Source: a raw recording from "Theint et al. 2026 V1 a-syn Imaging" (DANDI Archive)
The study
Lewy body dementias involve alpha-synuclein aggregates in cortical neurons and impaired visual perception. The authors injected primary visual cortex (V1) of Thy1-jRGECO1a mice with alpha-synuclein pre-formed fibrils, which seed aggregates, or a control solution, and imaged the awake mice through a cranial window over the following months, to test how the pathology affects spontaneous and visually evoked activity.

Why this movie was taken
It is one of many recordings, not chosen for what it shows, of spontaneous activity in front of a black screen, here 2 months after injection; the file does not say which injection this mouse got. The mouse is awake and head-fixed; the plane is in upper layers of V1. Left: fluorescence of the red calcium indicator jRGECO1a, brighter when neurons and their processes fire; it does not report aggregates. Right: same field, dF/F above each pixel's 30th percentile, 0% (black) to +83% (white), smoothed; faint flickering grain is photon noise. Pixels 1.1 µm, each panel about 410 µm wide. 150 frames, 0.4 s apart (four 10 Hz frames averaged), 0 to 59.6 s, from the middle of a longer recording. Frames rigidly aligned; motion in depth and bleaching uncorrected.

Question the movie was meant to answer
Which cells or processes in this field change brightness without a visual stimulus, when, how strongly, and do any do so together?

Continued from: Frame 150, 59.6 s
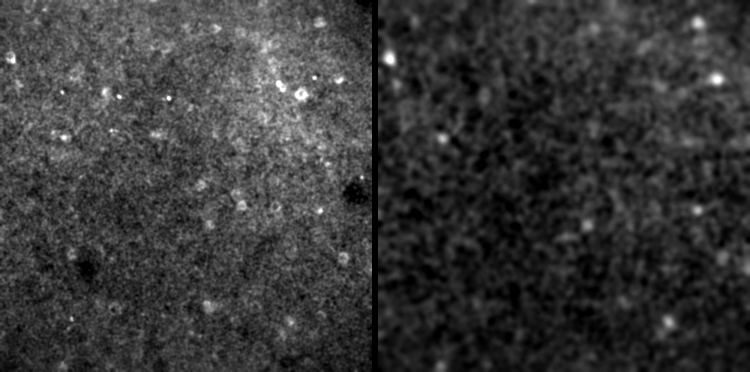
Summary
Thy1-jRGECO1a labels a subset of upper-layer V1 excitatory neurons. Spikes admit calcium and brighten the indicator, whose signal halves about 0.1–0.2 s after a response in Thy1 lines (PMC6181368), so cells bright over several frames were probably still firing. Without a visual stimulus, this network alternated between near-silence and brief episodes in which neuropil rose together with scattered somata.

Shared rises came at about 2.0–3.2, 5.2–6.0, 10.0–13.2, 27.6–28.0, 38.8, 43.2–44.0, 53.2 and 56.8–59.6 s. Neuropil rose about 5–17% in these, and up to 26% at 11.6 s, when brain motion was strongest. Lulls were deepest near 0.8, 16.4–16.8, 38.0, 40.8 and 48.4 s, when neuropil fell about 11–13% below its usual level. Recurrent or arousal-related input could drive the rises, but neither was measured.

One persistently bright, ringed neuron stood out. It reached or approached the top of the dF/F range at 0.0, 12.4–12.8, 14.0, 22.4–23.2, 29.6, 32.8–33.2, 38.8 and 43.2 s. Depth motion clearly disturbed the picture from about 10.4 to 14.4 s, so the rebound at 11.6 s is not secure evidence of a network volley. The stable puncta held close to their usual brightness for most of the rest of the minute.

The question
The movie answers it largely. Several dozen or more somata and compact bodies, some probable dendrites and the neuropil brightened spontaneously. The strongest somata reached or exceeded the +83% display limit, so their true peaks are unknown; neuropil swings were much weaker.

Cells did brighten together. Outside the motion period, up to about twenty were raised in one frame against a typical six. The number active followed the neuropil level closely, far more than when each cell's trace was shifted in time. The stable puncta did not brighten with the neuropil, so a change in illumination is unlikely.

Some combinations also recurred. A soma near the vessel and one about 280 µm away rose together at 20.0, 23.2, 38.8–39.2 and 58.4 s, more often than expected by chance. The ringed neuron joined them on the first three occasions and fired with the vessel-side soma alone at 43.2 and 46.4 s; its links are weaker. It also fired with a neighbour about 50 µm away at 29.6 and 31.2 s, but each often fired without the other. These pairs were picked out after the fact from one minute, so they suggest rather than prove an ensemble. With the injection unknown, the movie says nothing about alpha-synuclein effects.

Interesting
1. One neuron is bright even at rest and bursts repeatedly. It may express more indicator, or be hyperexcitable or calcium-overloaded. The repeated activity is secure; the cause is a guess. Follow it across sessions with targeted recording, then stain for phosphorylated alpha-synuclein.

2. Successive shared rises recruit partly different neurons: about a third of the cells in one rise recur in another, somewhat more than random drawing would give. Diffuse input might bring many cells near threshold, with a few excitable cells responding often and local noise selecting the rest. I have moderate confidence, because busier cells alone could raise the overlap. Record longer and in several planes with pupil and locomotion tracking, add a calcium-insensitive reference label, and compare overlap with shuffled data.

3. Several compact puncta stay bright while nearby neurons switch on and off. jRGECO1a is known to accumulate in lysosomes in mouse V1 (PMC4846379), so that is their likeliest identity, with lipofuscin as an alternative; they could mark degradative load. Their lack of activity-like changes is fairly secure, their identity is not. Test emission spectra and lysosomal markers, and compare counts between fibril- and control-injected mice.

